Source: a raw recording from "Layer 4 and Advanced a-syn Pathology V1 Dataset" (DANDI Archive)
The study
Alpha-synuclein preformed fibrils, which seed Lewy-like aggregates as in Parkinson's disease and Lewy body dementia, were injected into mouse primary visual cortex (V1), and neuronal calcium was imaged there in vivo. The collection covers layer 4 (Scnn1a-Cre:GCaMP8s mice, 3-6 months after injection) and advanced pathology (Thy1-jRGECO1a mice, 11-13 months).

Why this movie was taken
It is a spontaneous activity run in live Thy1-jRGECO1a mouse 1226, 13 months after injection; whether it received fibrils or was a control is not stated. Two-photon imaging shows jRGECO1a, a red calcium indicator in excitatory neurons that brightens when they fire and does not label aggregates. Left: fluorescence at fixed contrast. Right: dF/F in the same field against each pixel's 30th percentile, black 0% to white +30%; fine speckle is noise and embossed edges are tissue motion. The 150 frames span 0-59.6 s of the clip, about 0.4 s apart, each averaging 4 raw frames (10 Hz), rigidly aligned and smoothed in time and space, so fast events are blurred. Scale not recorded.

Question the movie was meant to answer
What calcium activity, if any, occurs in this V1 field during a spontaneous run, where and when?

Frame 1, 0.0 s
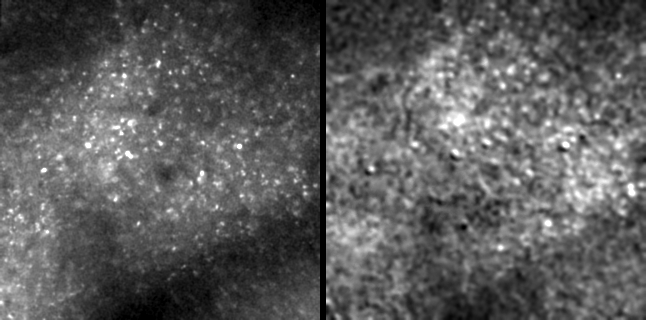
Excitatory neurons of mouse primary visual cortex, with the axons, dendrites and synapses of the neuropil around them, are being watched in a living animal. When a neuron spikes, calcium enters through voltage-gated channels, binds jRGECO1a and brightens it; pumps and exchangers then clear the calcium over a fraction of a second to seconds. Without a set visual stimulus, firing depends on recurrent cortical circuits, thalamic input and arousal. The study asks whether advanced alpha-synuclein pathology alters such activity, but this mouse's treatment is unknown and aggregates are not labelled.

At the start, the neuropil carries modest, patchy calcium signal: diffuse dF/F is higher in two or three broad areas than in the tissue between them, perhaps pooled activity of many fine processes, though slow baseline drift or a focus shift could do the same. A thin streak in the close-up may be a dendrite or axon. No cell body stands out as firing. The compact bright puncta look too small for somata; they are probably lysosomal jRGECO1a deposits, known from other work, or age-related lipofuscin, and several carry paired bright and dark edges, marking tissue movement rather than calcium. The dim bands are probably shadows of overlying vessels.

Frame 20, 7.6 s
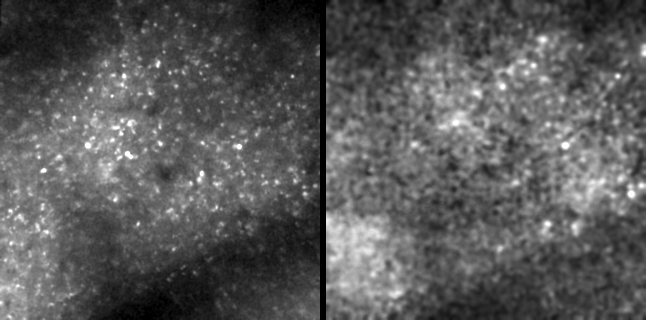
The neuropil's signal is uneven and slow over these 7.6 s, with no cell body firing a distinct transient. The clearest change is in the lower-left patch, which brightens by about 2.4 s, stays raised, and by 7.6 s spreads further toward the lower edge. A single jRGECO1a transient usually halves well within a second (PMC6181368), so firing would have to be repeated and unsynchronised in many axons and dendrites to hold the patch up this long. The compact puncta there argue for a different cause: they brighten by about 11% from the start to 7.6 s, roughly twice as much as the diffuse neuropil between them. Inert deposits should not gain from calcium, so this patch is probably moving into focus, with or without some firing.

The upper-central and right-hand patches persist with little net change, so there is no field-wide synchronous event. By 7.6 s several puncta in the upper right have brightened together. Boutons or dendritic segments could be active, but puncta moving into focus is at least as likely: the tissue's position is changing too, as the paired edges weaken. The thin streak noted earlier has not persisted, so it may have been motion or noise rather than a neurite.

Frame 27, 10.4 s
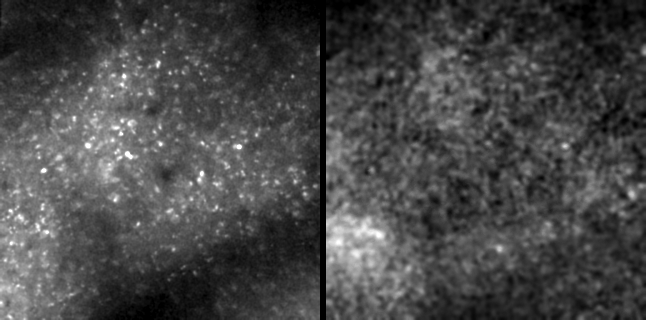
The neuropil quietens across most of the field, while the lower-left patch stays raised. Diffuse dF/F in the upper-central and right-hand tissue holds until about 8.8 s, then falls by 9.6 s and further by 10.4 s. Calcium clearance after a drop in pooled firing would fit a decline over one to two seconds, perhaps as a shared input or arousal weakens; arousal was not measured here.

The puncta in the upper right and near the right edge fade along with the neuropil around them. If they are inert deposits, as suspected, their fading points to tissue leaving focus; if they are boutons, it could be calcium falling. A mixture is possible, and dark edges beside some puncta show that movement continues.

The lower-left patch brightens toward its lower side until about 8.8 s, then its lower part dims, leaving a stronger core higher up. Its persistence argues against a uniform loss of fluorescence, but not against tilt or uneven movement. No cell body fires a distinct transient.

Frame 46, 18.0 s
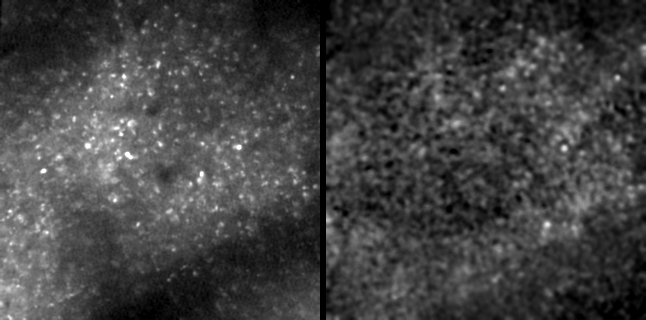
The neuropil's most sustained local signal, in the lower-left patch, ends here. Its core stays strong until about 11.6 s, steps down near 12 s, and no longer stands out by about 16 s. A decline spread over about four seconds is too slow for clearance after a single transient. The compact puncta in the patch lose about a fifth of their brightness between 10.4 and 16 s, far more than the diffuse tissue around them. If they are inert deposits, as suspected, the patch has mainly moved out of focus, and falling pooled firing is not needed to explain it.

Diffuse signal then rises modestly across much of the tissue near 16.8 s, including a broader, lower part of the lower-left patch, and falls by 18.0 s, remaining higher on the right. Puncta outside that patch do not brighten with it, so focus alone explains this rise poorly, and a brief shared increase in synaptic activity is possible. However, the shadowed band gains most in proportion, from about 12% to 20% above its baseline, although it contains little focused neuropil. Haze from tissue above the focal plane, or a background change, therefore probably contributes, and the field starts to shift sideways at the same time. No cell body fires a distinct transient.

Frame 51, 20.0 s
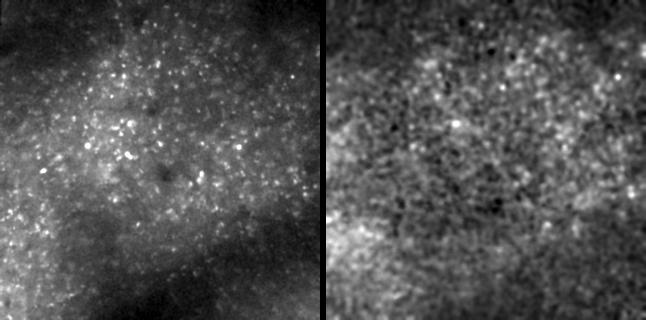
The neuropil's lower-left patch brightens again after its low point near 18.0 s. It changes little at 18.4 s, rises broadly toward the lower edge by 18.8 s, then strengthens into a core higher up that is brightest at 20.0 s. Pooled, unsynchronised firing could build over a second like this, but the patch's puncta gain about 16% from 18.0 to 20.0 s while the diffuse tissue around them gains about 7%. That points to the patch returning to focus more than to calcium entering its axons and dendrites. The patch's inner side follows the border of the shadowed band, so a vessel changing diameter might push the tissue up and down there.

Diffuse dF/F also rises in the upper and right-hand tissue from 18.8 s, and more where the tissue is bright than in the shadows, as neuropil activity would. Puncta in that tissue brighten alongside it and the field is displaced from 17.6 to 19.6 s, so firing and focus cannot be separated. One punctum near the centre brightens through 19.6 s and stays bright: possibly an active bouton, but more likely a deposit entering focus, because neighbouring spots darken at the same time. No cell body fires a distinct transient.

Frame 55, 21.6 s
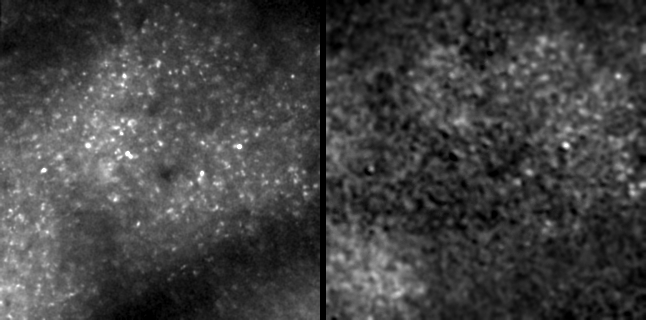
The neuropil loses diffuse signal across the left and centre of the field, while the upper and right-hand tissue stays relatively raised. The drop is slight until 20.8 s and then steeper, giving about a second of decline. That speed fits calcium clearing from many fine processes after pooled firing eases, but tissue movement offers a competing cause. Paired bright and dark edges sharpen around a punctum at the left by 21.6 s, just as the surrounding neuropil darkens.

The lower-left patch does not simply fade: its upper core weakens by 20.8 s, and the remaining signal lies closer to the lower edge by 21.6 s. Activity could have passed to neighbouring processes, but a shifting focal plane or vessel shadow would probably do the same.

The central punctum smears and dims by 20.8 s while another on the right brightens. Opposite changes in two lasting spots favour deposits moving through focus over active boutons. No cell body fires a distinct transient.

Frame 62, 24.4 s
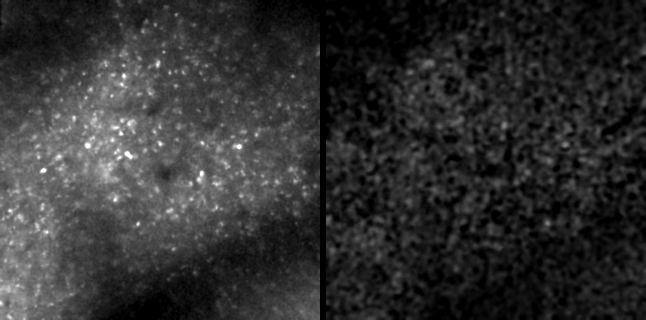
The neuropil settles to its quietest state so far. Diffuse dF/F on the right falls between 22.0 and 23.2 s, and by 24.4 s nearly the whole field sits close to baseline. Pooled firing easing, followed by calcium clearance over one to two seconds, fits this time course. However, the paired edges around the left punctum fade over the same period, as do the bright puncta near the right edge, so the tissue is also returning to its usual position and focus. That coincidence makes movement a probable contributor to the preceding raised signal.

The lower-left patch fades last. Its core moves back up by 22.4 s, shrinks through 23.2 and 23.6 s, and is nearly gone by 24.0 s. This down-and-up shift within a few seconds fits tissue or a vessel shadow moving better than activity passing between neurites, though local firing remains possible. No cell body fires a distinct transient.

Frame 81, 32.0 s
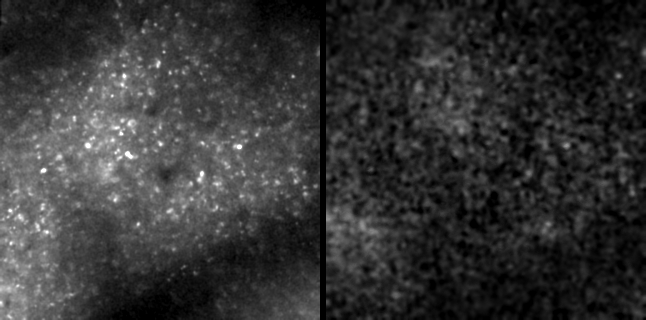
The neuropil leaves its quiet state with a rise that looks more like activity than most of the earlier ones. After little change through 26.8 s, diffuse signal rises by 28.0 s in the bright upper-central and right-hand tissue, while the shadowed bands hardly change and the lower-left patch stays low. Pooled firing across excitatory axons and dendrites would be confined to labelled neuropil in this way. Yet puncta brighten by about 5% and the neuropil between them by about 2%, so tissue coming into focus could produce much of it.

A second, brief rise near 29.6 s covers the whole field and collapses by 30.8 s, and is probably not neuronal. It adds almost the same amount of light to shadowed bands as to the brightest tissue, whereas calcium activity should add most where labelled processes are dense. Stray light or haze from above the focal plane fits better. The collapse coincides with a sideways jerk of the tissue, and the lower-left patch darkens most while its puncta dim.

By 32.0 s the upper-central and lower-left patches have recovered most strongly. In the lower-left patch the puncta brighten far more than the tissue between them, so it is probably refocusing. No cell body fires a distinct transient.

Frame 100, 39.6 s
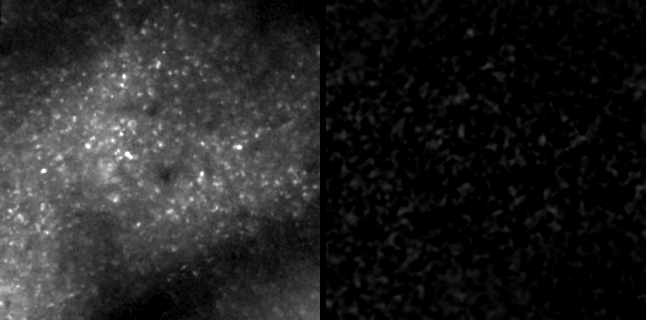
The neuropil makes one more broad rise, then runs down to baseline. Diffuse signal climbs across most of the field by 33.2 s and falls substantially by 34.4 s. Outside the lower-left patch the rise is modest and somewhat larger in bright tissue than in the shadows, so pooled firing followed by jRGECO1a clearance could contribute. But the puncta gain at least as much as the neuropil between them, and the shadowed bands rise too, so focus and haze remain equally good explanations. The slower decline to 37.2 s outlasts a single transient and probably reflects drift or bleaching.

The lower-left patch rises most strongly. Its puncta brighten by about 30% between 30.8 and 33.2 s, the tissue between them by about 9%, and both then fade. That is the signature of tissue passing through the focal plane rather than of firing. The patch is still faintly raised at 37.2 s and brightens once more, peaking at 38.0 s, with its inner side still following the shadowed band.

A weak rise at 38.4 to 38.8 s adds the same light to shadowed bands as to bright tissue, and puncta do not brighten with it, so a change in light or background is more likely than firing. By 39.6 s almost the whole neuropil is near baseline, and no cell body has fired a distinct transient.

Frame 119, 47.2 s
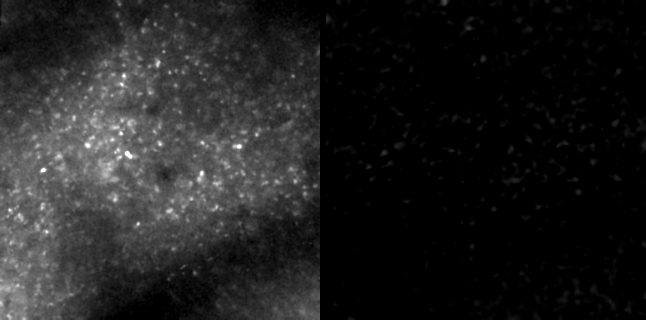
The neuropil sinks into its quietest state yet, with only a weak rise on the way down. Near 40.8 s diffuse signal increases by about 1% over much of the field, most clearly in the lower-left patch, and is mostly gone by 42.0 s. The small field-wide part is much the same in shadowed bands and bright tissue, and in the lower-left patch the puncta brighten more than the tissue between them. A background change plus a slight refocusing therefore explains it better than a bout of pooled firing. A fainter trace in the same patch at 43.2 s is too close to the background flicker to count as a separate event.

From 44.8 s the signal keeps thinning, until at 46.0 and 47.2 s most of the tissue lies at or below its baseline. Sparse firing is possible, perhaps under lower arousal or weaker input, but so gradual a decline is far slower than calcium clearance. The field makes several small sideways jumps between 43.6 and 47.2 s, and the puncta of the lower-left patch lose much of their brightness, so focus drift probably shares the cause with bleaching. The jumps themselves bring no rise in signal. The few specks left at 47.2 s look like noise or slight shifts of puncta. No cell body fires a distinct transient.

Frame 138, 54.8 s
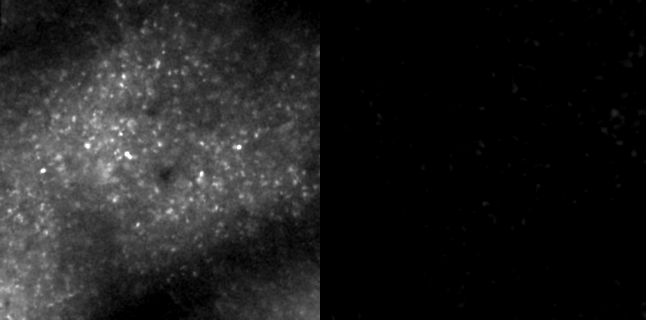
The neuropil shows no convincing firing and its fluorescence sinks slightly further, with almost all tissue at or below its baseline by 52.4 s. A weak, brief rise of about 2% crosses much of the field near 50.8 s and is gone by 51.6 s. It is larger in bright tissue than in the shadows, so a little pooled firing is possible, but puncta outside the lower-left patch brighten by a similar proportion and the field shifts immediately afterwards.

The lower-left patch is still changing, although the dF/F floor hides it. Between about 50.8 and 52.0 s its puncta blur and its diffuse fluorescence falls by about 8%; by 53.2 s the puncta are sharp again and the tissue has regained more than half of that loss. Blurring and refocusing of fixed structures within two seconds probably shows the tissue moving along the optical axis, as brain in awake mice can do by several micrometres (PMC7318612). The same motion probably produced much of this patch's earlier brightening.

jRGECO1a clearance takes only a second or so, so it cannot explain a signal still thinning after this long; drift and bleaching are better candidates. The small group of specks near the right edge at 54.8 s is no stronger than earlier flicker. No cell body fires a distinct transient.

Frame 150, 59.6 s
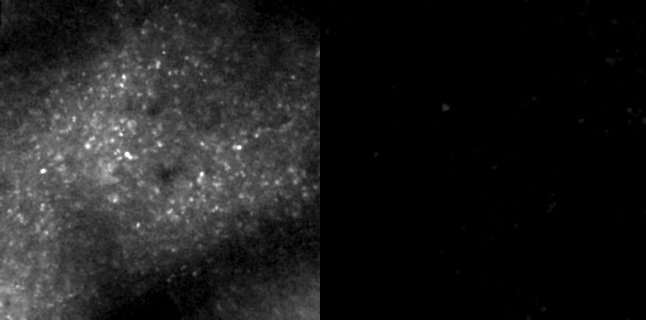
The neuropil shows no detectable bout of firing to the end of the clip, with almost all tissue at or below its baseline. The lower-left patch no longer registers in dF/F, but its fluorescence has only settled lower, without another defocus as sharp as the last. Isolated compact spots appear beside the dark central spot, fading in and out over about two seconds around 57.6 s, then in the lower right for about a second near 58.8 s, and above the central puncta at 59.6 s. A briefly active bouton or spine is possible, but a punctum shifting slightly in focus is more likely, because the field is moving sideways at the time. The larger puncta keep nearly their brightness, as expected of inert deposits, though their slow average loss continues.

Any pooled firing here is too weak to show above the drift. Because fluorescence has been falling throughout, a small calcium rise now would start below the baseline and be invisible in dF/F, so this apparent quiet is weak evidence that the neurons are silent. No cell body fired a distinct transient in the frames examined. Without a known treatment, the quiet cannot be attributed to alpha-synuclein pathology.

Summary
Excitatory neurons in this V1 field admit calcium when they spike, jRGECO1a binds it and brightens, and clearance returns the signal to baseline, with a half-decay of 0.1-0.2 s in Thy1 lines (PMC6181368). Here only diffuse neuropil signal varied; no cell body fired a distinct transient. Signal began raised and patchy, fell near 10 s, rose briefly near 16.8 and 20 s, and was near baseline by 24.4 s. Smaller rises came near 28, 29.6, 33, 38.5, 41 and 50.8 s. Two observations limit how many of these can be firing. The compact puncta, probably inert deposits, mostly brightened and dimmed with the neuropil, and in the lower-left patch about twice as strongly, which indicates focus. The rises at 29.6 and 38.5 s added nearly equal light to shadowed bands and bright tissue, which indicates stray light or haze. Fluorescence also fell about 19% across the clip. Puncta lost about 30% at the median but unevenly, some hardly at all, so focus drift joins any bleaching.

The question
The movie shows no calcium activity that can be assigned securely to neurons. The best candidate is the rise near 28 s, confined to bright upper-central and right-hand neuropil; the rise near 20 s has a similar distribution, and those near 16.8 and 33 s are mixed. Puncta brighten with all but the one near 16.8 s, and that one includes the shadows. In recordings from this mouse (a visual stimulation run a month earlier) and another mouse, processed the same way, cell bodies flash by tens of percent and neuropil rises without matching puncta changes, so activity that strong would have been visible here. Weak or brief events could still be hidden by averaging, and few somata are recognisable. Nothing here can be attributed to alpha-synuclein.

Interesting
The lower-left patch repeatedly brightens and dims beside a shadowed band. Its puncta blur near 52 s and sharpen again by 53.2 s, so the tissue there probably moves along the optical axis. A nearby vessel changing diameter might drive this, but that is a guess. Labelled vessels with a calcium-insensitive fluorophore, or tracking against a reference z-stack as done in V1 (PMC7318612), would test it.

The brightest puncta persist for the whole minute. They are probably lysosomal indicator, which is reported in these mouse lines (PMC6181368) and overlaps the lysosomal marker LAMP-1 in mouse V1 (PMC4846379), or lipofuscin; confidence is moderate. Emission spectra and age-matched mice without indicator would separate the two, and phospho-synuclein staining would show whether any coincide with aggregates.

A thin process near the right edge is visible from the start, faintest near 24.4 s and clearest at the end. Its contrast grows while the surrounding fluorescence falls, so it is probably a neurite drifting into focus; sustained calcium in it is less likely.

